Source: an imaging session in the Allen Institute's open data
# Cells that wait for two motions to disagree

Near the surface of this mouse's primary visual cortex sits a neuron that most experiments would call unresponsive. It ignores drifting gratings and a small patch of moving dots, and it barely notices a whole screen of dots. But when the patch moves up while everything around it moves down, its fluorescence triples. A neighbour about 55 µm away does the same job for horizontal motion.

These cells are the sharpest part of a signal for relative motion that was clear in primary visual cortex and faint in a higher area viewing the same spot. They worked in an animal that hardly walked, whose visual cortex kept falling into a 4 Hz rhythm, and whose body twitched to one particular direction of flow.

## The system and the experiment

When an animal moves, the whole image slides across its retina. An object that moves on its own gives itself away by sliding differently from its surroundings. Detecting it requires a comparison between motion in one place and motion nearby.

The Allen Institute's OpenScope programme imaged excitatory neurons carrying the calcium indicator GCaMP6f in one four-month-old female mouse for 69 minutes. She was head-fixed on a wheel and had no task. Four areas were recorded together, each at two depths between 127 and 239 µm, in layer 2/3. There were 207 cells in primary visual cortex (V1), 122 in the lateromedial area (LM), 120 in the posteromedial area (PM) and 209 in the field aimed at the rostrolateral area (RL).

After receptive-field mapping, gratings and blank screens, she saw one-second bursts of dots on black. The dots filled a central patch roughly 25° wide, or the whole screen, or the patch and the background moving in different directions. Either all the dots or 60% of them moved together, and on a few trials none did. Below, "forward" means towards the nose, as inferred from the usual screen layout. Unless stated otherwise, dot results come from the first 1,633 of 2,024 trials, before the motion signal faded.

Activity depended on the dot display in 58% of V1 cells, 66% of LM cells, 55% of PM cells and only 3% of RL cells. Receptive fields in V1 and LM clustered near the patch's edge, about 10° from its centre, while most in PM lay some 25° to the side. V1 against LM is therefore the fair comparison. The mouse walked for less than 1% of the session.

## 1. Some V1 cells respond to a combination but not to its parts

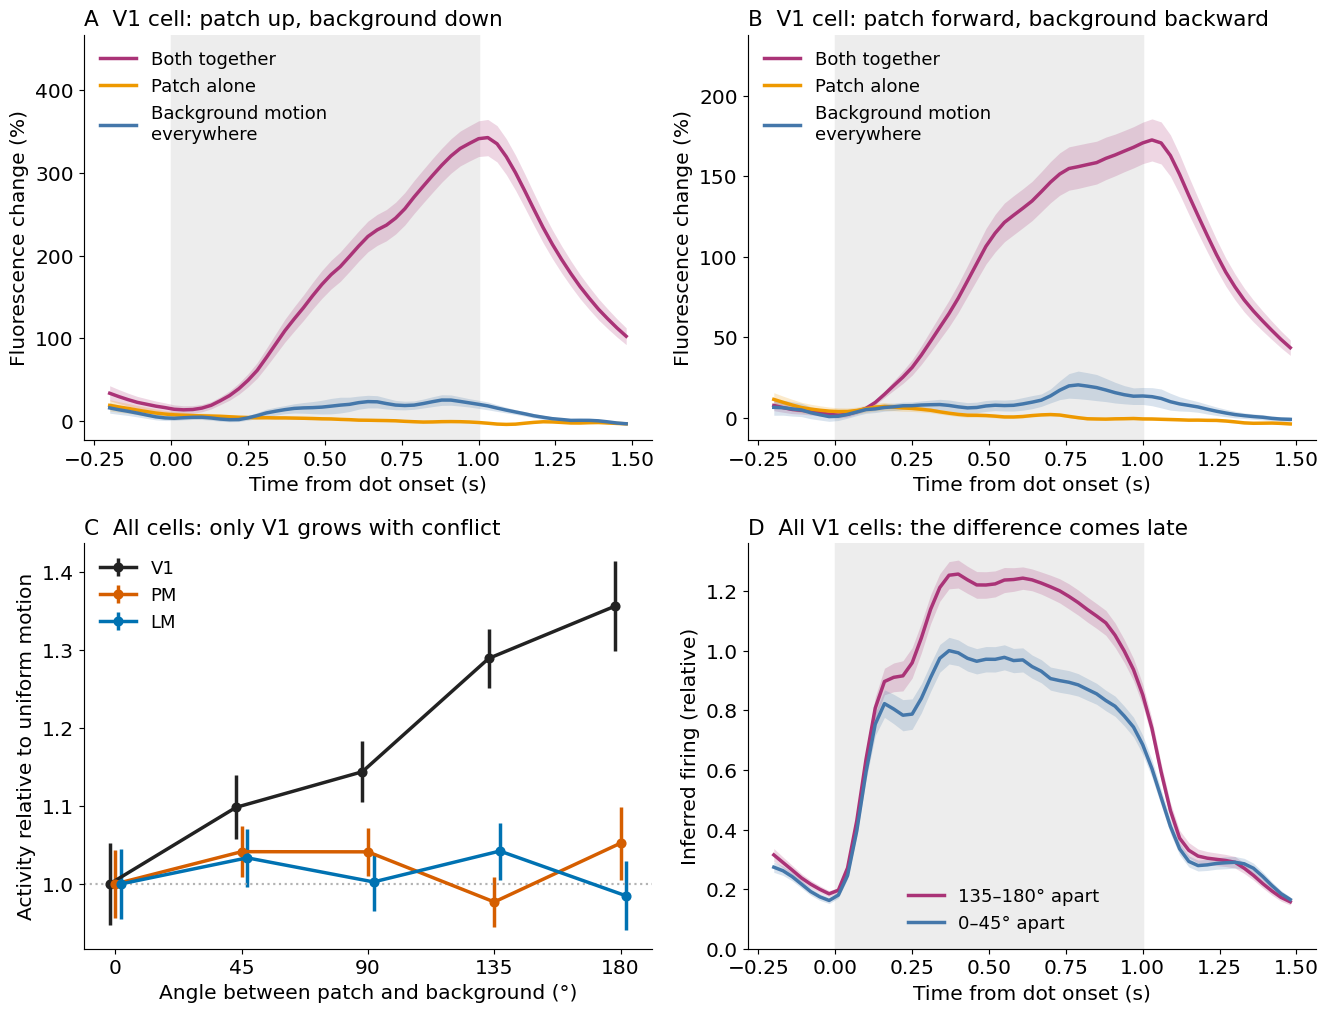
The cell in panel A rose 214% above its resting fluorescence when a roughly upward patch lay on a downward background. The same patch alone gave 1%. Uniform downward motion gave 17% and uniform upward motion 16%. Its neighbour (panel B) gave 121% for a forward patch on a backward background, and no more than 11% for either component.

Mere disorder did not satisfy them. Dots moving in all directions at once gave only 12% and 6%. Fully coherent dots in the preferred pattern gave 288% and 167%, and 60% coherent dots about half that. Each cell needed its two motions in a particular arrangement, though perpendicular motions could still give up to about half the response.

Most such cells were far weaker than these two. In all, 16 V1 cells (8%) responded more to their preferred combination than to any of its components, on trials not used to find that preference. Two LM cells, one PM cell and no RL cells did so. One of the LM cells was nearly as selective as the V1 pair.

Excitatory cells at the surface of the mouse superior colliculus are known to be boosted by an oppositely moving surround (Barchini and colleagues, 2018). The V1 cells here might inherit such a signal through the thalamus. They might instead sum two direction-selective inputs from adjoining parts of the visual field and fire only when both arrive. The patch never changed position, so a cell that detects an object cannot be told from one that detects shear along its edge.

## 2. V1's conflict signal builds slowly and leans on a few cells

Across all V1 cells, activity climbed with the angle between patch and background (panel C). Opposite motion gave 36% more than uniform motion (95% interval 19–54%). LM changed by −2% and PM by +5%, neither distinguishable from zero.

Pupil size, eye position and wheel movement did not vary with this angle, and the gain persisted on trials with a still wheel. The patch's border cannot explain it alone, because opposite motion also beat a patch that differed by only 45°, by 23%.

The signal was concentrated, however. The gain was 46% at 127 µm and 19% at 225 µm, but four upper-plane cells supplied about half the total, and without them both depths gained about 20%. Three of the four also responded strongly to incoherent dots, so part of the signal may simply report mixed directions.

The gain was large on vertically moving backgrounds and only 5–8% on horizontal ones. Among single V1 cells, 29 grew with conflict and 7 declined. That imbalance narrowed to 21 against 13 once fluctuations shared with the neuropil, the surrounding mesh of axons and dendrites, were discounted.

The signal also took time (panel D). V1 began firing within about 0.1 s, but conflict made no reliable difference to its average during the first 0.2 s. It added 25% over the next 0.3 s and 30% thereafter. The two sharpest cells were already selective at about 0.2 s but reached half their peak firing only at 0.28 s, whereas cells driven by a lone patch did so at about 0.1 s. Such a delay would suit a comparison made through recurrent or feedback connections, though slow summation towards a high threshold would also produce it.

LM leaned the other way, favouring agreement. As whole-screen dots went from incoherent to fully coherent, its activity rose by about 20% while V1's fell by about 20%. With only 37 incoherent trials, each change was marginal, though the two areas reliably differed. My guess is that this part of LM pools motion over space, while V1 emphasises local differences.

## 3. A background changes which cells carry the patch

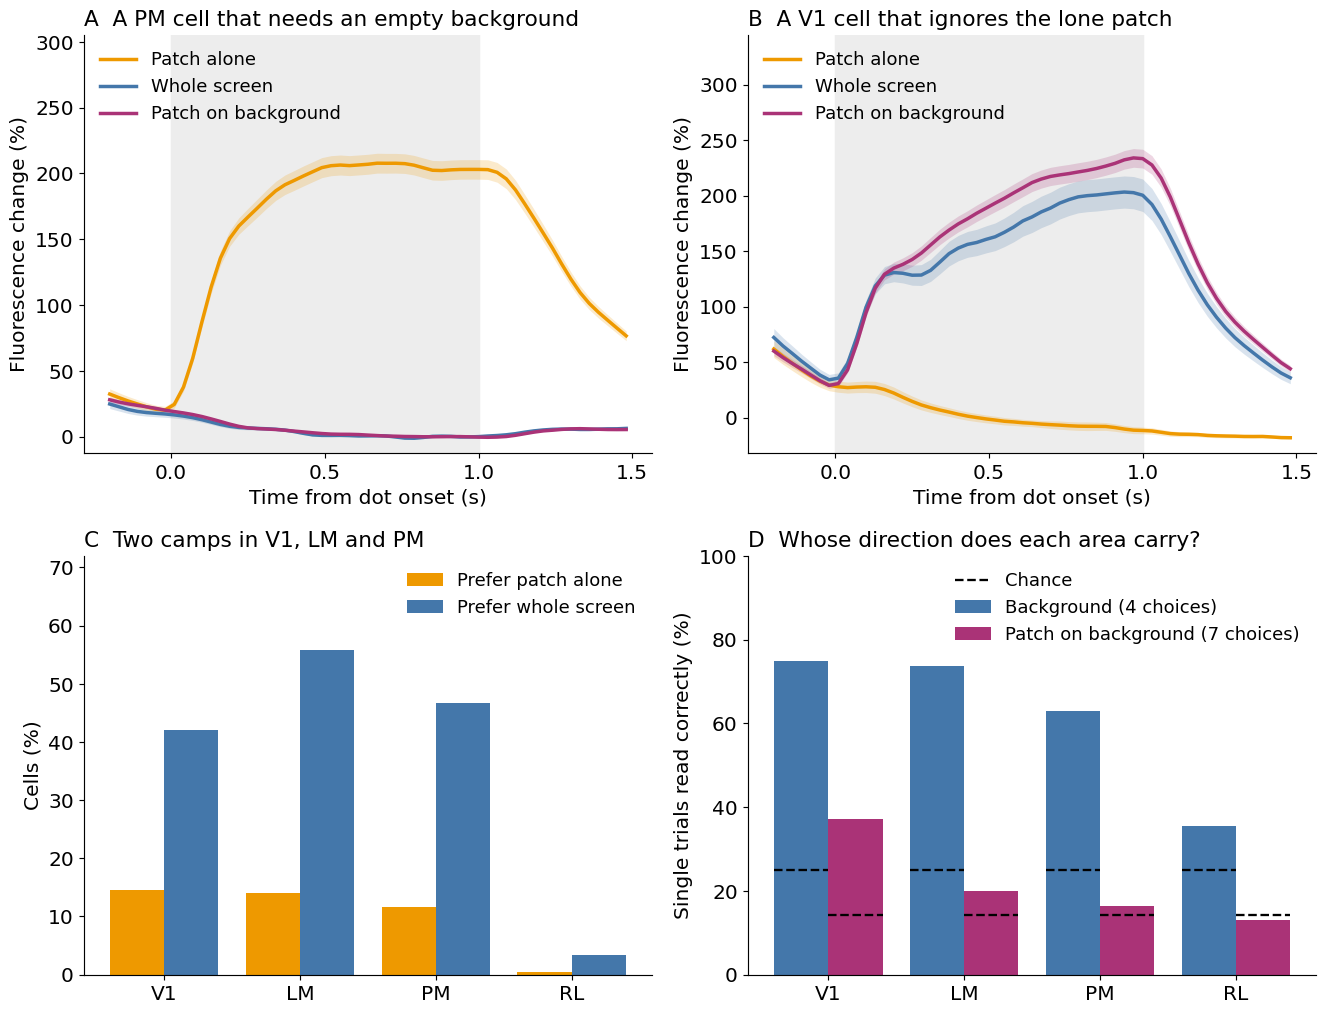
The most dependable cell in the session was in PM (panel A), with a receptive field on the patch. It responded on 95% of trials with the patch alone, rising by 198% on average. It did so for every direction, and even for incoherent dots. Adding a background cut the response to 2%. It signalled something small in an otherwise empty scene.

Cells that preferred the lone patch made up 12–14% of V1, LM and PM (panel C). In the typical one, filling the screen removed 70–80% of the activity. Larger groups preferred the whole screen: 42% in V1, 56% in LM and 47% in PM, or about a third in each once the neuropil was discounted. The cell in panel B is an extreme case. Some of these cells probably just had receptive fields outside the patch.

A background moving in a different direction did not rescue the patch cells. As a group, those in V1 gave 13.5% to the lone patch, 2.4% to uniform motion and 2.7% to a conflicting display. Their suppression was present from the first 0.1 s, before the pupil could react to the extra light. Stationary dots were never shown, so light rather than motion could be the cause.

The background therefore acts in two ways. It rapidly silences one set of cells, largely regardless of direction, and it later helps to drive another set when the directions disagree. Somatostatin interneurons, which tend to prefer large stimuli (Dipoppa and colleagues, 2018), are candidates for the silencing, and some suppression may already be present in the input from retina and thalamus.

V1 best reported the direction of a patch on a background (panel D). It could be read from single trials 37% of the time in V1, 20% in LM and 16% in PM, against a chance level of 14%. V1 still reached 32% when limited to as few cells as the others. PM did not report even the lone patch's direction. The background's direction was available in all three areas, at 75%, 74% and 63% against a chance level of 25%. Together they reached 88%.

V1's work was also unevenly shared. Ten cells produced 41% of its inferred firing to screen-filling dots, and nine of them rose by no more than about 5% to their best grating. In LM, seven of the top ten dot cells rose by more than 50% to a grating. Only one stripe width and speed was tested, on a brighter screen, and it left two-thirds of all V1 cells equally quiet.

## 4. V1's response nearly halves when the cortex rings at 4 Hz

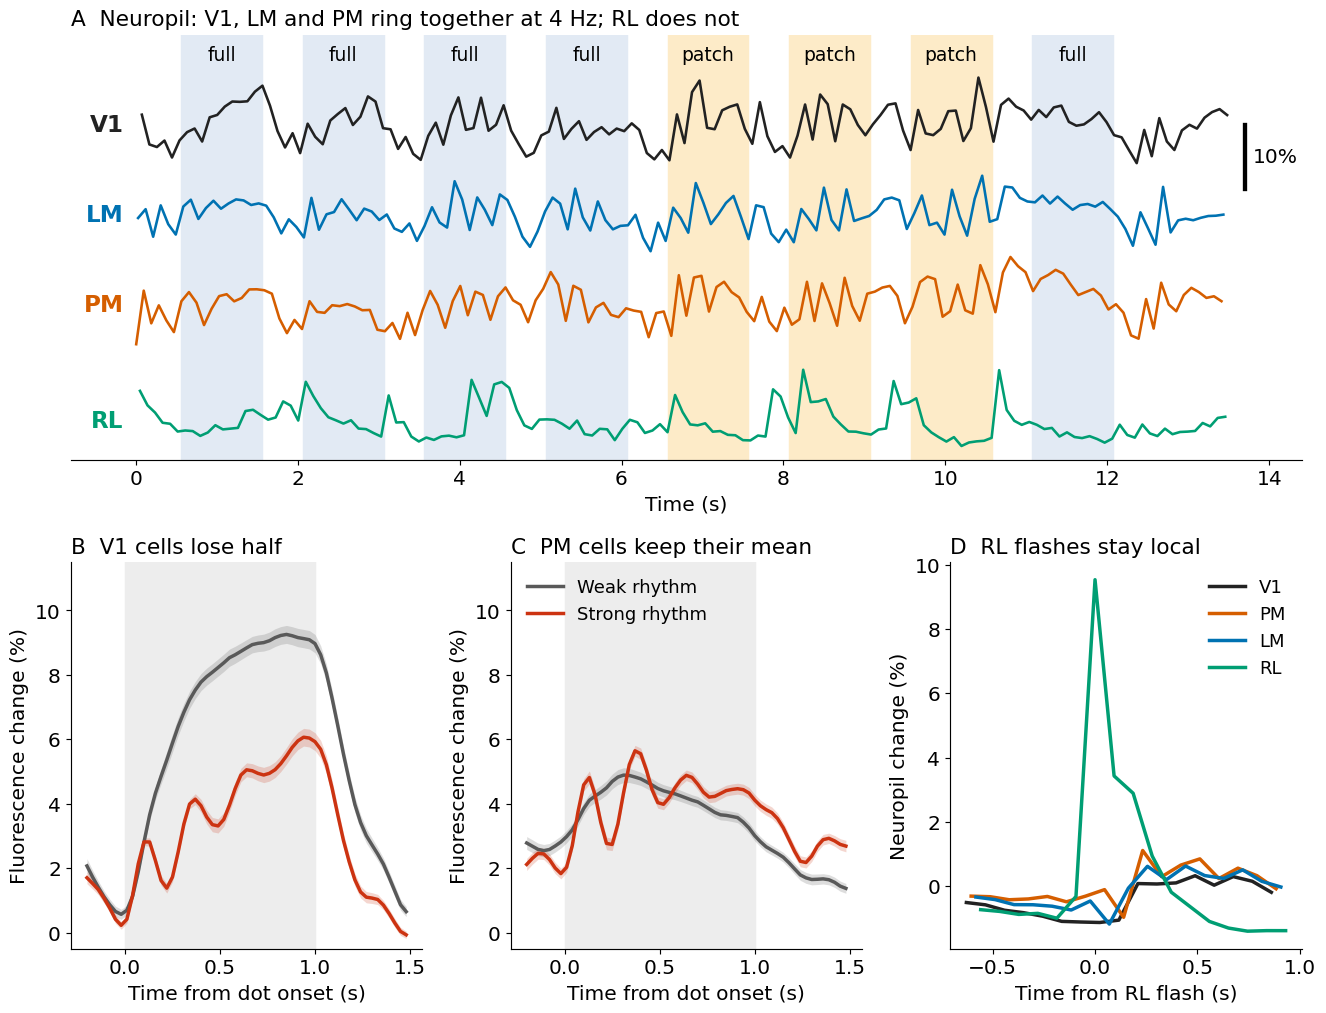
The onset of the dots often set the cortex ringing at 3.9 Hz (panel A), although nothing in the dot display repeated at that rate. The neuropil of V1, LM and PM rose and fell together, with a coherence of about 0.8 on a scale from 0 to 1. The inferred firing of 19% of V1 cells, 45% of LM cells and 39% of PM cells was locked to the rhythm in the other areas. RL, imaged in the same scan, scarcely took part, which argues against movement of the brain as the cause.

The rhythm needed stillness. Strong ringing, a level reached only 5% of the time on a blank grey screen, filled about a fifth of still trials and none of the 121 trials with clear wheel movement. It was about twice as large with the smallest pupils as with the largest.

The stimulus determined how long it lasted. About a quarter of trials began with strong ringing, whatever the display. Late in the stimulus, 28% of lone-patch trials were ringing, but only 5% of screen-filling trials. A screenful of dots appears to start the oscillation and then quench it.

Among screen-filling trials with a still wheel, V1 activity was 46% lower in the most rhythmic third than in the least rhythmic third (panel B). This held with the rhythm measured outside V1, and after allowing for pupil size, eye position and time in the session. LM and PM pulsed but changed their means by only −7% and +7% (panel C), the net of a rise in their upper planes and a fall in their lower ones. Background direction remained readable, slipping from 92% to 82% correct, and V1's preference for conflict survived. With the lone patch, V1 lost only 10–17%.

Visually evoked 3–5 Hz oscillations are known to reduce the responsiveness of mouse V1 neurons (Einstein and colleagues, 2017) and have been tied to the loop between thalamus and cortex (Nestvogel and McCormick, 2022). This is probably the same rhythm. A plausible account is that thalamic cells in a resting animal answer a sudden stimulus with bursts and pauses, until sustained broad input pushes them into steady firing. The pauses would cost most in V1, whose firing is otherwise the most sustained.

## 5. The RL field keeps its own time

Only one of 209 RL cells had a detectable receptive field, about the number expected by chance. The field was not entirely blind: background direction could be read from it on 35% of trials, against 25% by chance.

It also stood apart. Trial-to-trial fluctuations in LM's mean activity correlated at 0.56 with both V1 and PM, and V1 and PM correlated at 0.31. RL's correlations with the three were only 0.05–0.16.

What RL did instead was flash (panel D). About 12 times a minute its neuropil brightened abruptly, by an average of 13% in the upper plane and 7% in the lower, and recovered within about 0.3 s. The other areas showed no matching flash. The events continued on blank screens and had no clear relation to dot onset. They occurred 14 times a minute during stillness and about once a minute during sustained movement, which argues against a movement artefact.

Cell bodies brightened no more than the tissue around them, and fewer than 1% produced a large transient in a typical flash. The events thus look like synchronous input with little local firing.

They may be abnormal. Steinmetz and colleagues (2017) described brief epileptiform events in some GCaMP6 mouse lines, including one of five mice of this genotype. Those events were largest in somatosensory and more frontal cortex and usually spared visual cortex. RL borders somatosensory cortex, so this field could lie at the edge of such a zone. Normal synchronous activity of resting somatosensory cortex is the alternative, and only an electrical recording could decide. This field should not be taken as typical of RL.

## 6. Forward flow makes the mouse twitch

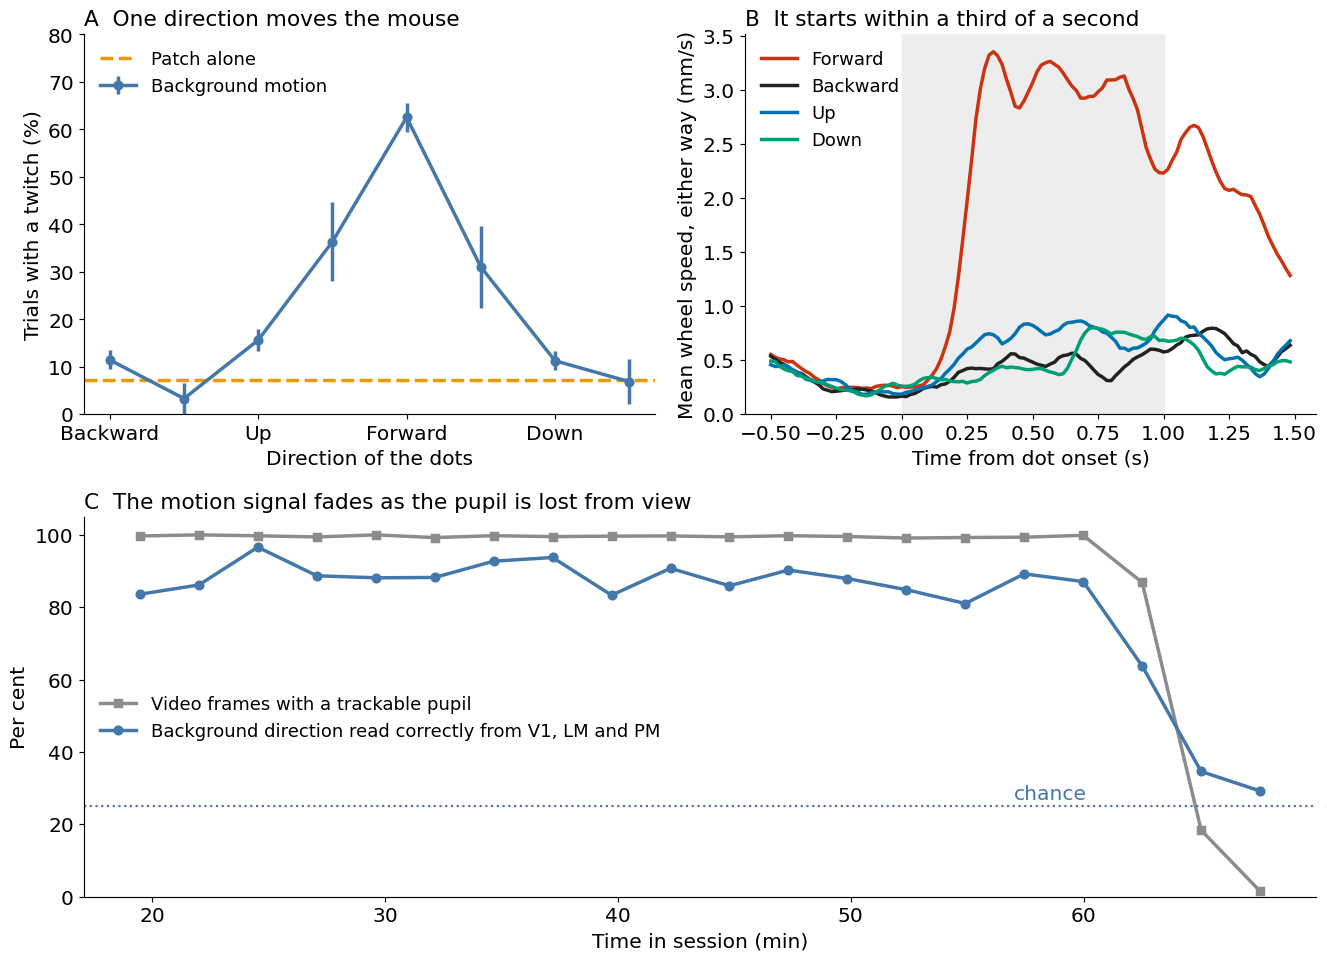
Although the mouse hardly walked, her body was tuned to direction (panel A). When the background flowed forward, she jogged the wheel on 63% of the 259 trials that began at rest. Backward, upward and downward flow did so on 13%, the two forward diagonals on about a third, and the lone patch on 7%.

The twitch rocked the wheel by about 2 mm, with a median delay of 0.37 s, and average wheel speed was already rising by 0.2 s (panel B). It was nearly as likely with 60% coherent dots as with fully coherent ones. It did not habituate, occurring on 58% of forward trials in the first ten minutes and 81% in the last ten usable minutes. The eye also drifted with the background, farther for forward than for backward flow, but just as far for downward flow.

Forward flow is what an animal sees when it slips backward, so the twitch may be a postural correction. The brainstem nuclei that stabilise gaze horizontally are known to favour this direction, as do the cortical cells that project to them (Liu and colleagues, 2023). That pathway is a plausible source, but it was not recorded.

The imaged cells gave no warning. Activity in the half second before the dots, or in their first 0.2 s, did not reliably predict whether a forward trial would end in a twitch. The neuropil of V1, LM and PM instead peaked about 0.2 s after twitches began, including those made before the dots were ever shown. Nor did twitches create the cortical direction signal, which was still 84% accurate on trials without them.

RL's flashes heralded other movements, but not this one. A flash fell just before or at the start of only 3% of twitches to forward flow, but 21% of all other movements from rest, against 6% expected by chance. Most flashes led to nothing, and the lead was too short to establish which caused which.

## 7. In the last minutes, the motion stopped getting through

From about minute 61, the cortical motion signal faded (panel C). In the final five minutes, background direction could be read on only 30% of trials, no better than chance, and V1's sustained response to screen-filling dots was gone. Forward flow produced a twitch on only 6 of 22 trials.

The cells themselves were still there. Their resting brightness was unchanged, and the areas kept firing at 77–117% of their earlier rates. Light got through, since dot onset still set the neuropil ringing. What changed was the eye. The pupil had been trackable in over 99% of video frames and was now found in only 10%. The eye's tracked outline grew erratic and finally about 30% smaller.

My guess is that a film of secretion, perhaps with narrowing lids, blurred the dots. The eye video was not available to confirm this. With direction signal, reflex and pupil image failing together, a cause at the eye is more likely than adaptation in the circuit.

## What this session suggests

In this mouse, a background of dots quickly silenced the cells that report a lone object. From about 0.2 s, a different, small set of V1 cells began to report that the motions disagreed. LM and PM mostly carried the background, which was also what the body reacted to.

This rests on one field per area in one resting animal, and on a handful of very active cells. It does not show that higher areas lack relative-motion signals at other depths or during running. It does show that a neuron nearly silent to each of two stimuli can be among the most strongly driven in V1 when they appear together.

